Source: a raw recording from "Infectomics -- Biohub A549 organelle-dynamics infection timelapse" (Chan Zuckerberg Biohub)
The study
Live A549 human lung adenocarcinoma cells carrying fluorescent reporters were imaged in 3D over time on Mantis, a correlative label-free and light-sheet fluorescence microscope. Three conditions were filmed with this marker, 81 fields each: uninfected control (well B2), Dengue virus at MOI 5 (B3) and Zika virus at MOI 5 (B4). The collection pairs label-free and fluorescence views of organelle dynamics during infection.

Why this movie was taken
It is one of the 81 Zika fields, not chosen for what it shows; it may be uneventful. Left panel: fluorescence, green = CAAX-mScarlet (plasma membrane), magenta = H2B-IFP (nucleus). Right panel: label-free phase of the same field, one plane. 11 frames, 120 min apart, from 5 h to 25 h after infection (taking the archive's 'hours post perturbation' as the first frame). 0.260 µm per pixel. No channel reports which cells are infected. The fluorescence is a projection that may not span the full cell depth, shown at gamma 0.7 with fixed contrast; the brightest parts can saturate. Bleaching, drift and focus are uncorrected. Fields of one well can overlap, so they are not independent replicates.

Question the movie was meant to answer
Do the shape, membrane, nuclei or number of cells in a Zika-exposed well change between 5 h and 25 h, and if so, how and when?

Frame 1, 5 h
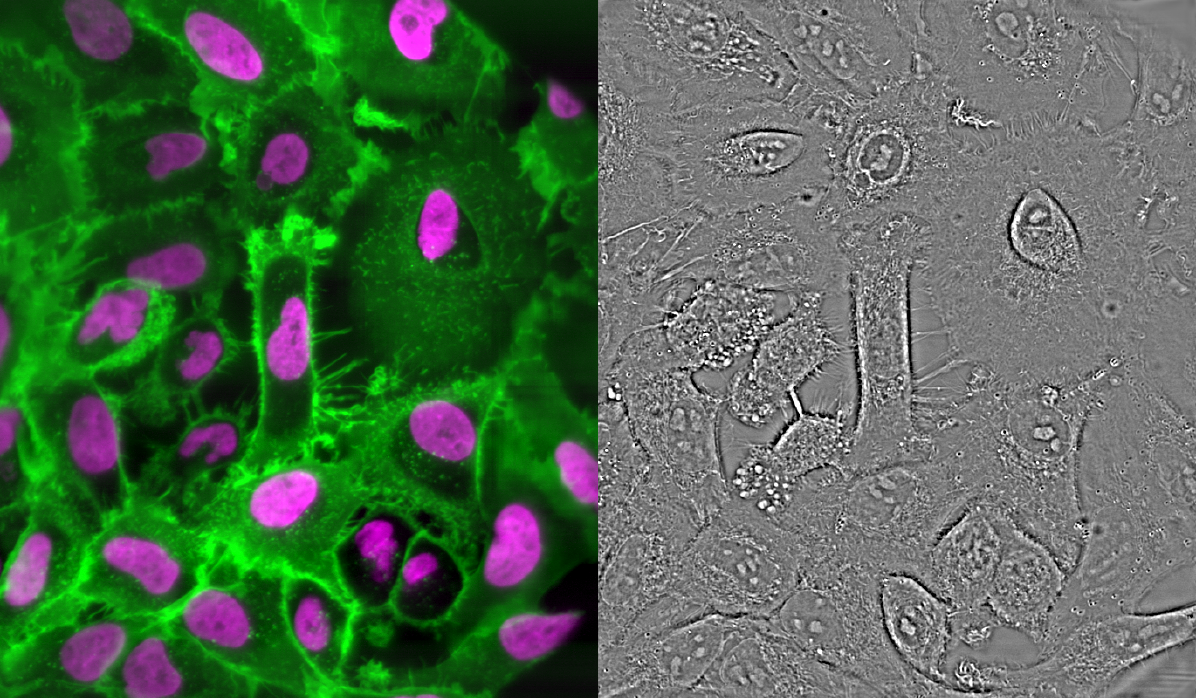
This is a near-confluent sheet of A549 lung epithelial cells, which normally spread, adhere to their neighbours, crawl and divide. CAAX-mScarlet, held in the membrane by a lipid anchor, outlines the cell surface, and H2B-IFP marks chromatin. Zika virus enters by endocytosis and builds its replication sites on ER membranes, which neither marker labels, so the movie can reveal infection only through later effects on shape, nuclei, division or survival.

At 5 h, known flavivirus timing puts infected cells at early translation and genome replication, generally before much progeny is released. Most cells here look healthy: they are flat, with smooth oval nuclei, distinct nucleoli in phase and ruffled, membrane-rich borders. A strap-shaped cell is tethered by fine lateral fibres, either filopodia or retraction fibres left as it narrowed.

The sheet is already uneven. Several small, compact cells beside a gap have deeply notched nuclei, and phase shows clusters of refractile vesicles among them. Flavivirus replication compartments can indent nuclei, but this early, stress or pre-existing variation is at least as likely. Two adjoining cells with little membrane signal and small, irregular nuclei may be recent daughters, though no division has been seen. These cells form the baseline for judging later change.

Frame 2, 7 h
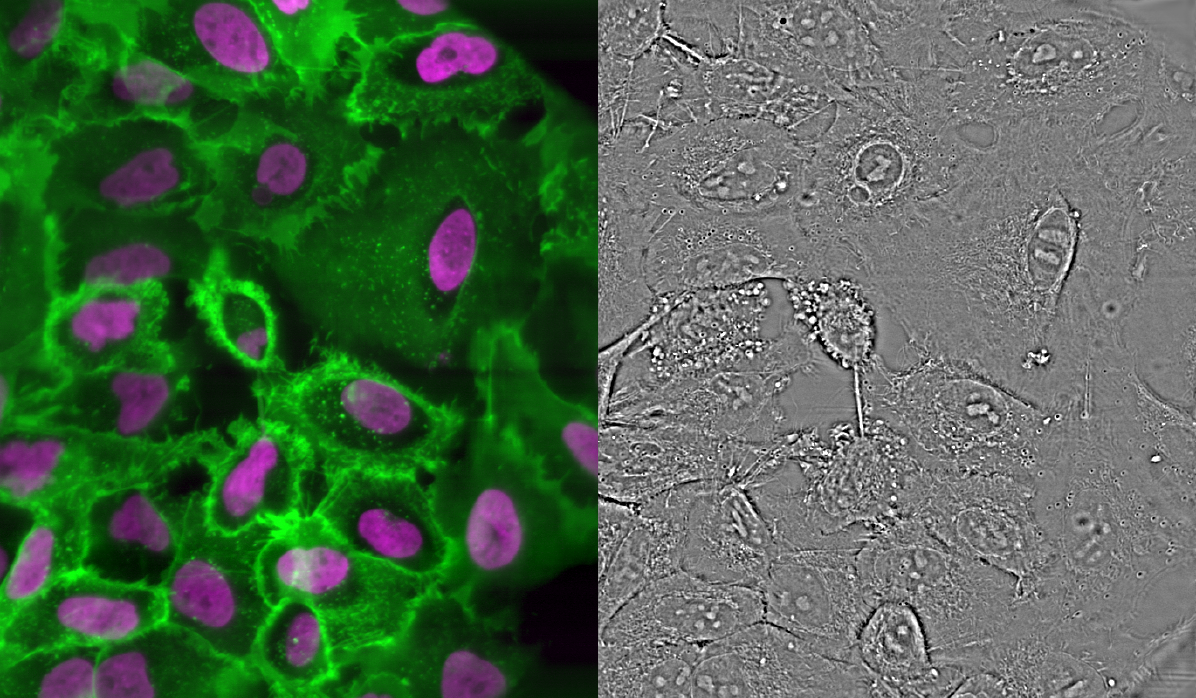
The sheet is remodelling rather than dying: cells have changed shape and neighbours within two hours, with no clear loss of nuclei and no mitotic figure. The strap-shaped cell has lost its long form. Its likeliest successor is a shorter cell nearer the lower group with the same pear-shaped nucleus and, allowing for general fading, the same H2B content. Adhesions at its far end would have released and actomyosin contraction pulled the body in, but a 2 h gap leaves this match uncertain.

Beside the gap, a small cell packed with refractile vesicles has narrowed to a spindle with a dense membrane rim and its nucleus displaced to one end. A thin, taut tether joins it to that shorter cell, and a faint H2B thread about 20 µm long runs along it from nucleus to nucleus. It is therefore probably a chromatin bridge, the kind left when chromosomes fail to separate fully, and tension in it could draw out the lower nucleus. The pairing is odd for sisters: no thread was visible at 5 h, and the small nucleus shows only about a seventh of the other's H2B signal.

Where the two small, irregular nuclei lay, at least one larger, smoother nucleus now occupies a spread cell, mildly supporting post-mitotic daughters. None of this points specifically to Zika.

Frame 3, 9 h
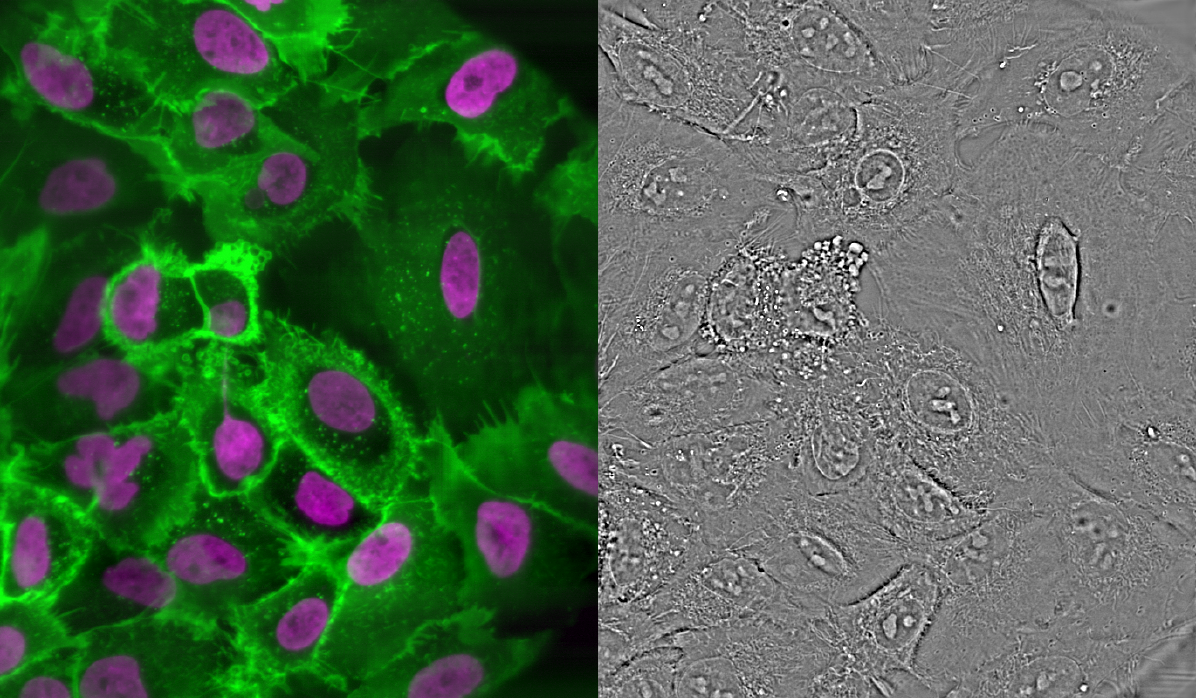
The small stressed cell beside the gap has broadened and now meets its neighbour along a straight, shared membrane border. CAAX-mScarlet outlines hollow rings along its free edge where phase shows refractile spheres, so many of these "vesicles" are probably surface blebs, where membrane has lifted off the actin cortex. Its nucleus is small but not fragmented, so this is not clear apoptosis.

The chromatin bridge persists and is easier to see: a straight H2B thread, still about 20 µm long, runs from the pointed tip of the lower nucleus to the small nucleus above. The cells are probably still mechanically coupled through it, with tension sharpening the tip. An incomplete chromosome separation at an earlier division is the usual source of such a thread, although the small nucleus still shows far less H2B than its partner. Bridges are common in cancer lines and do not implicate Zika.

Neighbours have spread into most of the gap, so motility is intact. One nucleus is now deeply lobed, with no sign of mitosis; its cause is unclear.

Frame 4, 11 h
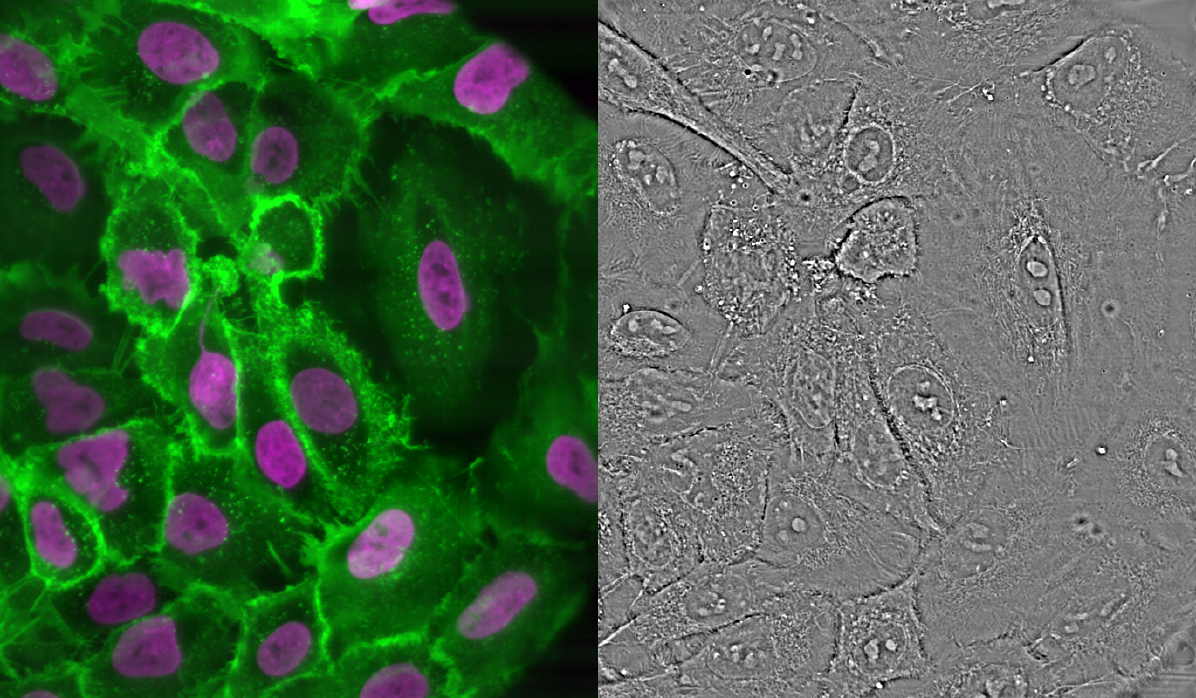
The two stressed cells beside the gap have pulled apart. Their straight shared border is gone, and the smaller cell has lost most of its blebs and has a compact, sharply defined edge, so its cortex has probably re-anchored to the membrane. Its nucleus stays small and dim and has not fragmented; the cell is still attached, though its health is doubtful. A knot of membrane and refractile material remains between the separated cells.

The chromatin bridge has not broken. Its H2B thread now curves past this knot and still reaches the small nucleus, which it draws out to a point. The curve suggests that tension has fallen as the cells moved, while the unbroken thread keeps the two nuclei paired.

The left neighbour has flattened, yet its nucleus is ragged and folded again, as it was when first seen at 5 h. Altered cytoskeletal forces or lamina weakness could do this; Zika is possible but unproven. Elsewhere, the deeply lobed nucleus has become more compact, showing that some distortions partly reverse. No mitosis or widespread damage is visible.

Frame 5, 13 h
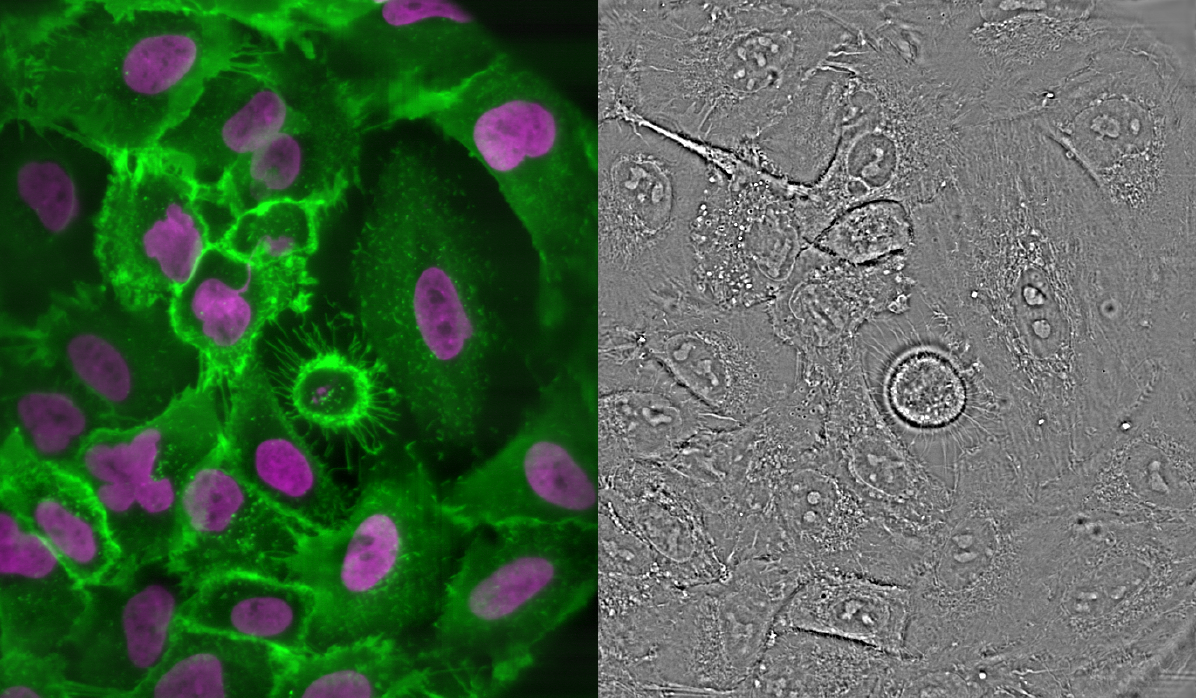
A cell in the lower group has rounded up, most likely to enter mitosis, the first candidate division here. It is probably the spread cell that had a large, smooth oval nucleus at 11 h. Its adhesions have loosened while cortical tension pulled the body into a smooth sphere, leaving membrane-lined retraction fibres radiating to its former footprint. Only small H2B patches show inside, about a twentieth of that nucleus's earlier signal, probably because the chromosomes sit above the imaged depth; the intact, unblebbed cortex argues against apoptosis, but without a visible metaphase plate death is not excluded. If it is mitosis, cells in this well are still cycling.

The cell with the chromatin bridge has moved up toward the small stressed cell. Its nucleus is now notched, and the thread loops slackly between the two nuclei, still joined to both, so the bridge has lost tension without breaking. The small cell has spread into a lens shape, its nucleus still dim.

The deeply lobed nucleus to the left has become strongly lobed again, so its apparent recovery was temporary. None of this identifies Zika as the cause.

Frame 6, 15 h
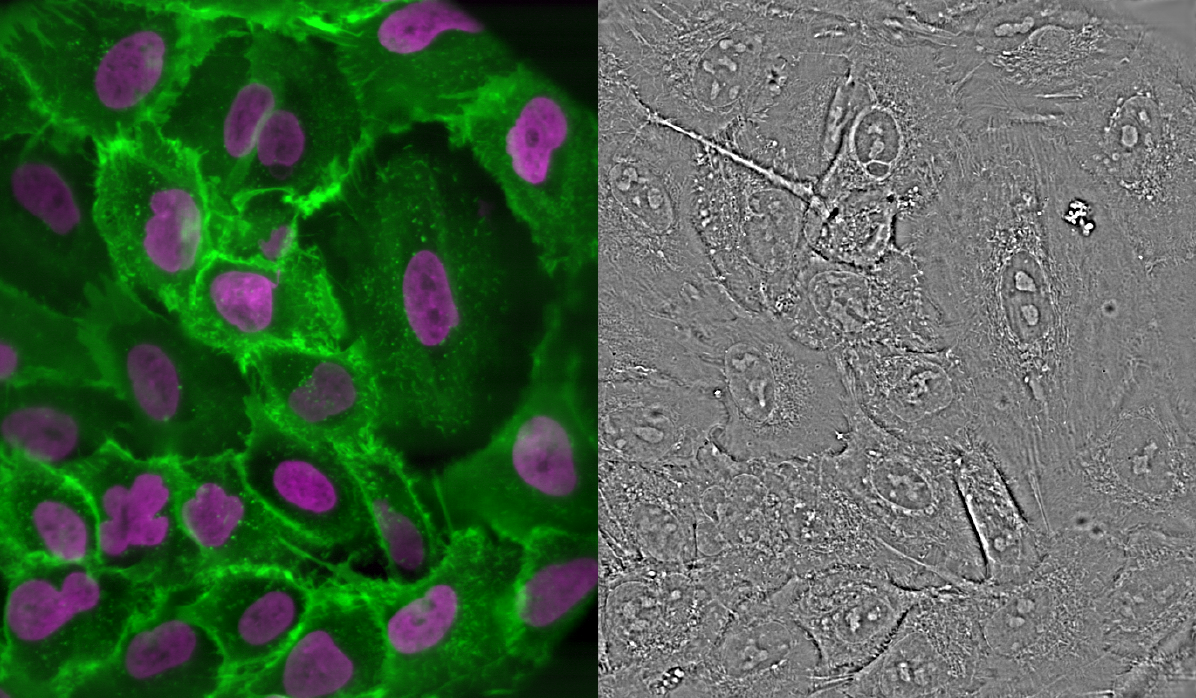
The rounded cell has most likely divided, which supports the mitosis reading at 13 h. Its sphere and radiating retraction fibres are gone, and two spread cells with similarly dim H2B nuclei now lie in and just below its place, holding roughly half and a third of the H2B signal of the 11 h nucleus. One is broad, with a notched nucleus and CAAX-mScarlet puncta beside the notch, probably endosomes or Golgi; the other is narrow and still thick-edged in phase. If they are sisters, mitosis, cytokinesis and re-adhesion all fitted within about four hours, the interval between the spread cell at 11 h and the spread pair, so at least one cell in this Zika-exposed well still divides. Anaphase was not caught, so the pairing is inferred.

The bridge partner has spread and its nucleus has rounded out, another reversible distortion. The chromatin thread has shortened to a few micrometres as the nuclei drew together, but it still reaches the small cell's nucleus.

The lobed nucleus persists, and its neighbour and a bright nucleus below are more indented. A refractile cluster with faint H2B signal has appeared over the large cell, probably dead-cell debris of unknown origin.

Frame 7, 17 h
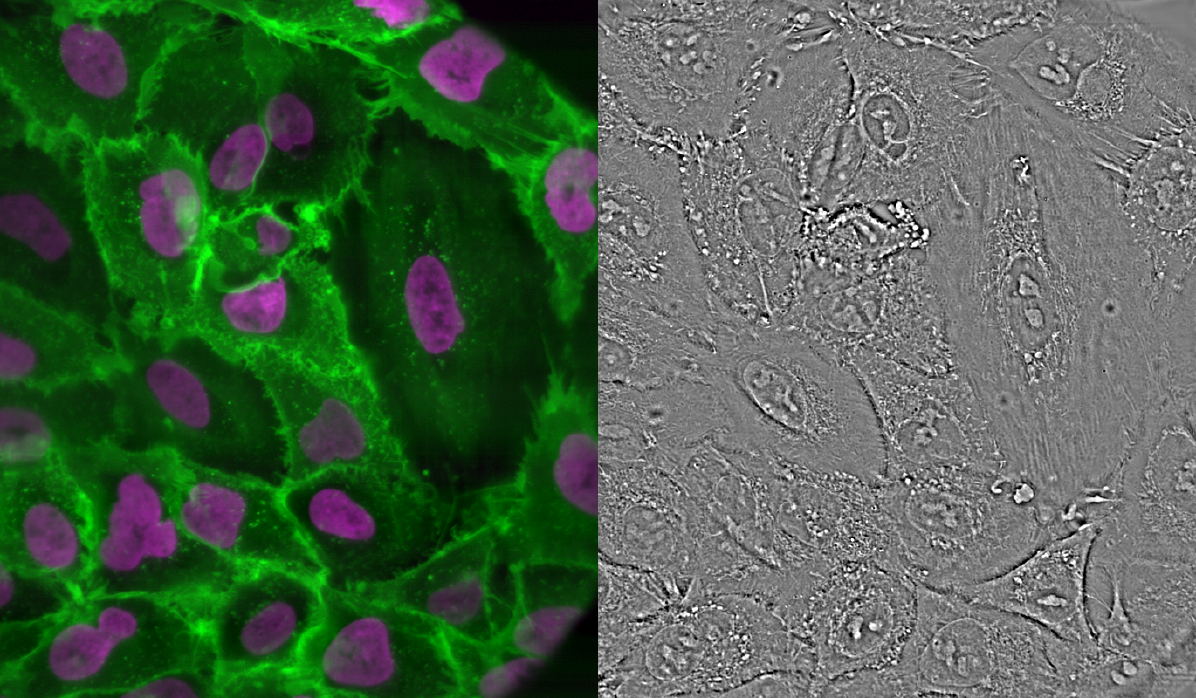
The two probable daughters are completing their return to interphase and separating, as normal post-mitotic cells do. The broad one has spread, though its dim nucleus is still notched. The narrow one has probably crawled down and become a flat, angular cell with concave edges slung between adhesion points, a sign of actomyosin tension. The neighbour with the bright oval nucleus has extended a thin lamella into the vacated space, so spreading and migration remain intact.

The small stressed cell has relapsed. It has lost its lens shape, and dense refractile vesicles and bright CAAX-mScarlet knobs crowd its margin again, probably renewed blebbing. The long process that ended beside it in phase is gone; it was probably the trailing tail of an elongated cell that had crawled out of view. The small cell's nucleus is unfragmented, so death is not established. Its partner's nucleus is flattened where a membrane border presses on it, suggesting mechanical deformation. The chromatin bridge no longer spans the two nuclei: only a small point remains on the partner's nucleus, so the thread has probably snapped or been reabsorbed.

The lobed nucleus persists. The refractile cluster has left its place over the large cell, supporting loose debris. No mitosis or spreading damage is visible.

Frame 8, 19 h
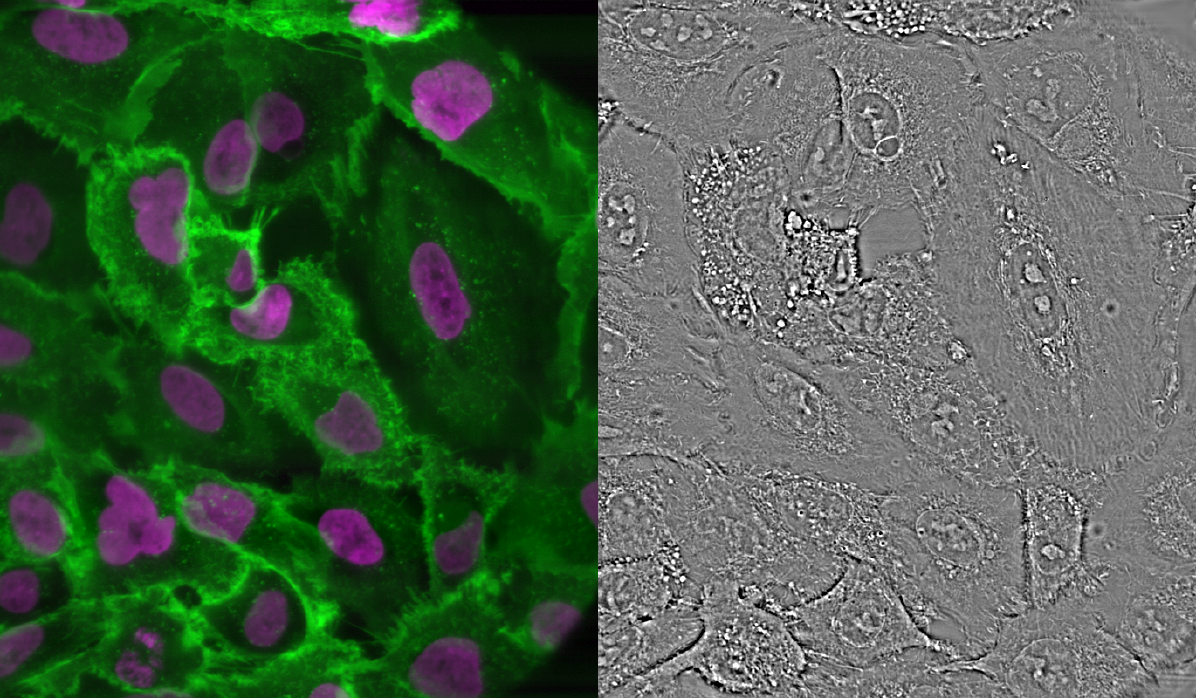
The small stressed cell has lost its hold on the far side of the gap. Its blebbed margin has withdrawn toward its left neighbour, leaving a smooth patch, probably bare substrate, and short CAAX-mScarlet fibres at its corner, consistent with contraction outpacing adhesion. Its nucleus is now a narrow teardrop, still intact. The partner's nucleus has bent into a crescent around the membrane border, strengthening the mechanical-deformation reading; no chromatin thread remains between them.

The left neighbour is stressed again: its cytoplasm has refilled with refractile vesicles, as at 5–9 h, and its nuclear notch has deepened. Vacuoles, lipid droplets or engulfed debris could explain the vesicles. Zika can cause vacuolation in other cells, but nothing here identifies infection, and this cell's vesicles come and go.

In the lower group, a cell whose nucleus was bilobed at 17 h has thickened and become granular, and its H2B now forms coarse clumps and threads. This is most likely chromatin condensing for mitosis; nuclear fragmentation is less likely but not excluded. The probable narrow daughter has become strap-like, and most other cells remain spread.

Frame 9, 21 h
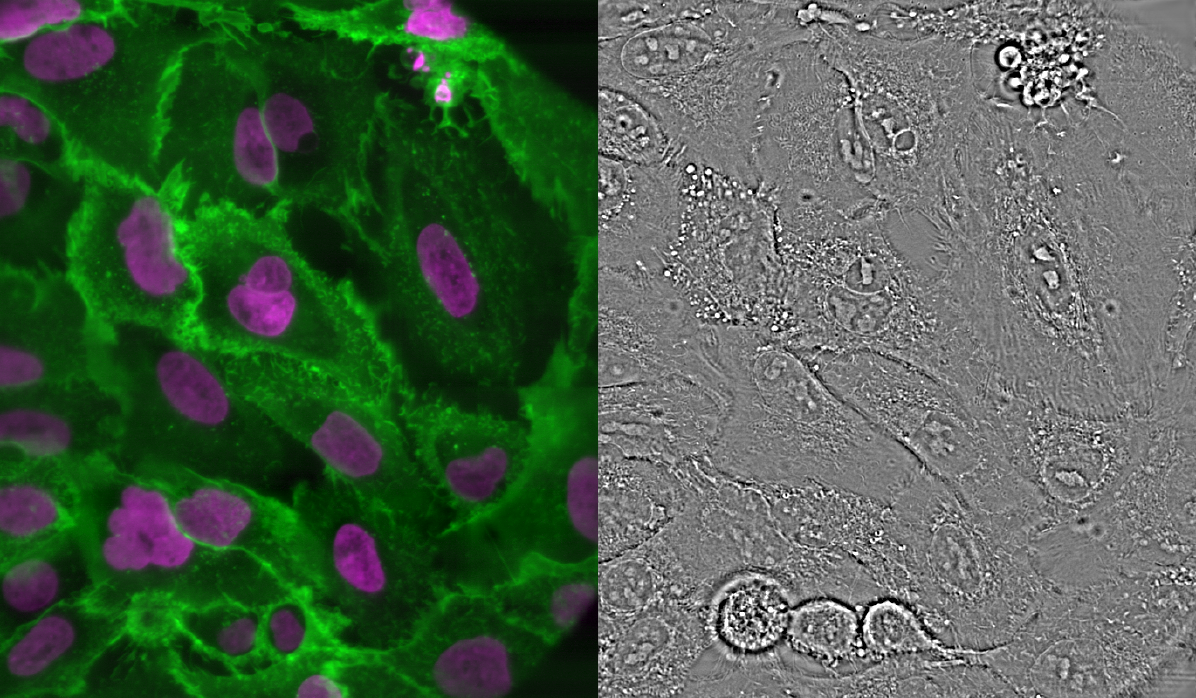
The small stressed cell no longer stands apart from its partner. Its blebbed margin is gone, and one spread outline now holds a smaller rounded nucleus pressed against a larger lobed one. They may share one cytoplasm through cell fusion or, if the bridged cells were sisters, a late failure of cytokinesis. However, a faint CAAX-mScarlet arc still lines the contact between the nuclei, where a bright border lay at 19 h, so a membrane may persist and overlap or engulfment is equally possible. The left neighbour still carries vesicles.

At the upper edge, a cell has most likely died by apoptosis. Small, intensely bright H2B bodies sit in a refractile, blebbed cluster with CAAX-mScarlet retraction fibres. The upper-edge cell whose large, rounded nucleus lay there at 19 h is the likely victim, since that nucleus is gone and none matching it lies nearby.

In the lower group, two thick, adjoining cells with small oval nuclei are probably new daughters: together they hold about the H2B of the single nucleus seen there at 19 h. Beside them, the cell with clumped chromatin has become a granular sphere with radiating retraction fibres and no H2B in the imaged depth, like the rounded cell at 13 h, so mitosis is more likely than death. Division probably continues alongside this death, and neither identifies Zika as the cause.

